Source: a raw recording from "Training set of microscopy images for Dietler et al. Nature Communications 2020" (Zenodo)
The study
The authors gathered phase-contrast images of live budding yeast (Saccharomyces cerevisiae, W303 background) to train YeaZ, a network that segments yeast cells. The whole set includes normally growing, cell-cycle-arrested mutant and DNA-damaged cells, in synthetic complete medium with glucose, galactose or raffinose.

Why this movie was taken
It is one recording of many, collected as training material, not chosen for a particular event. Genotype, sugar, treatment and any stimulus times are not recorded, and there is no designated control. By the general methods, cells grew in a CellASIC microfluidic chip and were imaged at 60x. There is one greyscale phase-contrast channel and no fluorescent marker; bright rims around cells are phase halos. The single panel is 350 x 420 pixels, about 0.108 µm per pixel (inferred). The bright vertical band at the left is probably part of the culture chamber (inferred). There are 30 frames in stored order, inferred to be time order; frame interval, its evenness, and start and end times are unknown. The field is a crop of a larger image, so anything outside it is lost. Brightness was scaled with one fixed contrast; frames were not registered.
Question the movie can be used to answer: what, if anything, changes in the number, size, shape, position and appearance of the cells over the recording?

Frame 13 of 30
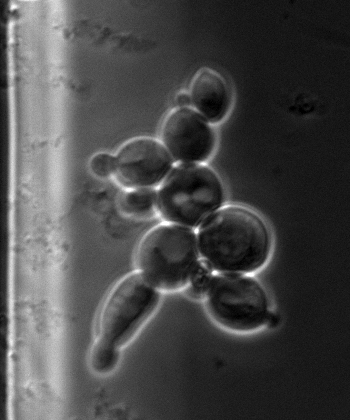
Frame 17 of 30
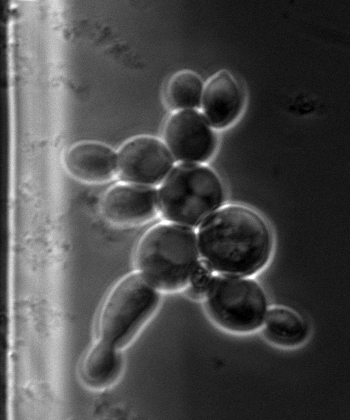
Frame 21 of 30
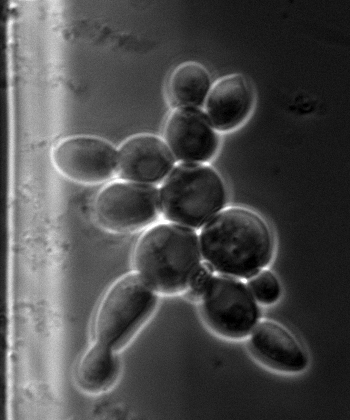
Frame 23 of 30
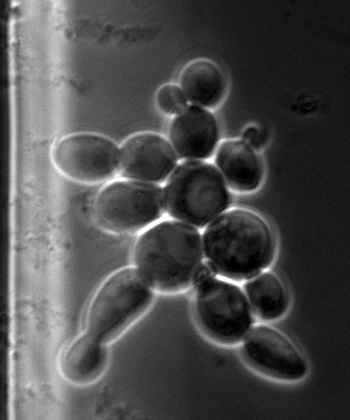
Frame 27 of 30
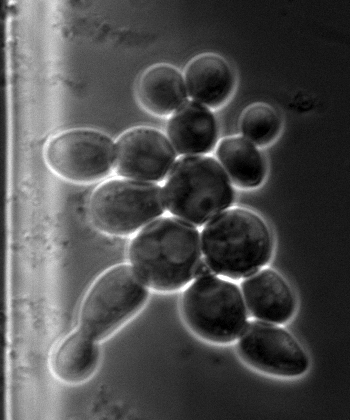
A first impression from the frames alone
A cell polarizes in the shared budding wave, keeps a bare point, then buds elsewhere about ten frames later. Seen: the end cell is rounded through about frame 10. It becomes pointed at frames 11 to 13, exactly when five neighbours form buds. It then keeps a small nipple with no bud through frame 22. At frame 23 a bud is present, and a corner that is probably the old point faces a different way. Inference: the cell joined the same polarity wave but did not complete septin-ring or bud assembly at the distal pole, and later used a new site. This resembles an aborted bud or a shmoo-like projection. It could also reflect competition between distal and proximal landmarks. Weak point: the large rotation between frames 22 and 23 leaves the bud site uncertain, and the pale apex before the roll suggests the cell was tilted.

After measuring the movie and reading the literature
One pointed yeast cell stalls before budding
When its neighbours began to bud, one yeast cell formed only a point and kept growing without a bud for about ten frames; it then budded, probably but not certainly from a different part of its surface.

What cannot be tested comes first. The recording is one phase-contrast plane with no strain record and no marker, and the key cell rolls between frames 22 and 23. Whether its bud is away from its old point, and why it stalled, are therefore not settled.

What is seen is a near-synchronous budding wave. In the main movie 5 of 7 other cells bud at frames 10-13, and two crops inferred to be the same field show the wave too. Cells often form a corner that becomes a bud. Of 8 such points resolved by eye, 7 became buds within one or two frames and 1 did not.

The exception is the end cell of the chain. Its apex, 132-136 degrees at frames 7-9, narrows to 104 by frame 18, so slow tip growth lasted longer than the first reader stated. The cell grows by more than half in area without a visible bud and is gradually turned as its mother's bud enlarges beside it. A small bud is present at frame 23 and probably emerged near frame 22 (a rough fit).

Is that bud on the point? No nub is visible on the tip at frame 22, and the same line profile does detect a small bud on the mother. Turning earlier outlines onto later ones disfavours the point as the neck in 9 of 9 comparisons, 0.68-0.70 against 0.81-0.89. Against this, the method cannot tell the outline from its flip, its control ranked the flip first, and after the roll no apex as sharp as before is found; the lower end is blunt. The area drop fits a tilt. Relocation is the better reading, not a demonstrated one.

The simplest account is an incomplete bud attempt followed by a later bud. Cells lacking G1 cyclins and given a short Cln2 pulse can enter Start partly and not bud, and the dataset includes related strains. That cause is untested here. The later buds at frames 19-23 are scattered and give no sign of a second pulse. One round cell in another crop also misses the wave, without a point, so missing the wave is not tied to pointing. A mating projection is unlikely.

The nearest paper opened, Charvin 2010, already has partial commitment without budding. What would be new is a lasting point later abandoned for another site, and that rests on one cell with an unresolved roll.

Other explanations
(1) The bud grew from the point itself after a long pause, with the relation hidden by an out-of-plane roll: about 0.25. For: abrupt move, 12% area drop, pale apex, no sharp apex elsewhere afterwards. Against: overlap 0.68-0.70 against 0.81-0.89; no nub at f22. (2) The point is a tilted or squeezed rounded end: about 0.15. For: pale apex, cell partly out of the focal plane. Against: it appears with the wave and lasts about 10 frames through slow rotation. (3) Mating projection: about 0.03; 7 of 8 pointed cells bud at once and no pheromone is recorded. (4) Competition between distal and proximal sites, as a cause within the main explanation rather than an alternative to it: untested. A small bright spot at the proximal corner at f22 fits an emerging bud, but may be merged halos. Remaining probability: other causes.

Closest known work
Nearest: PMC2797597 (opened; Charvin 2010). In cln1,2,3 MET3pr-CLN2 cells a 5-min pulse leaves 20% with partial, reversible Whi5 exit and no bud; in Sic1-4A-blocked cells a second pulse makes budded cells bud again. Same: uneven commitment after a common trigger (the trigger is only inferred here). Left as new: one long-lived visible point and a possible later bud elsewhere, not mentioned in the passages read. PMC2194624 (opened; Charvin 2008): pulsed CLN2 synchronizes budding; no stalled points in the passages read. PMC5536948 (opened): before Start an optogenetically induced Cdc42 site dissipates when a new one is induced; no visible outgrowth described in the passages read. PMC13434654 (opened), PMC2291192 (opened), PMC13721752 (opened): related topics, no match in the passages read. PMC4728132 and PMC8116050 (search openings only): competition between polarity sites.

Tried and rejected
Splice or stage drift as cause of the f22-23 change: rejected; the chamber edge shifts about 0.3 px vertically and 1.7 px horizontally at that step. Projection or averaging: no projection, averaging or registration is recorded; this is a single phase-contrast plane, so tilt or roll could change both the apparent apex and its relation to the bud, and remains open. The excerpt keeps this cell in view throughout. Point formed only at f11-13: corrected, it sharpens to about f18. A corner of matching sharpness after the roll: my first wording was too strong; the end is blunt with two corners. A shared second wave: withdrawn, the later buds are scattered over f19-23. First overlap run gave no output; a check replaces it. Not run, because it cannot be: z-stack, markers, strain identity.

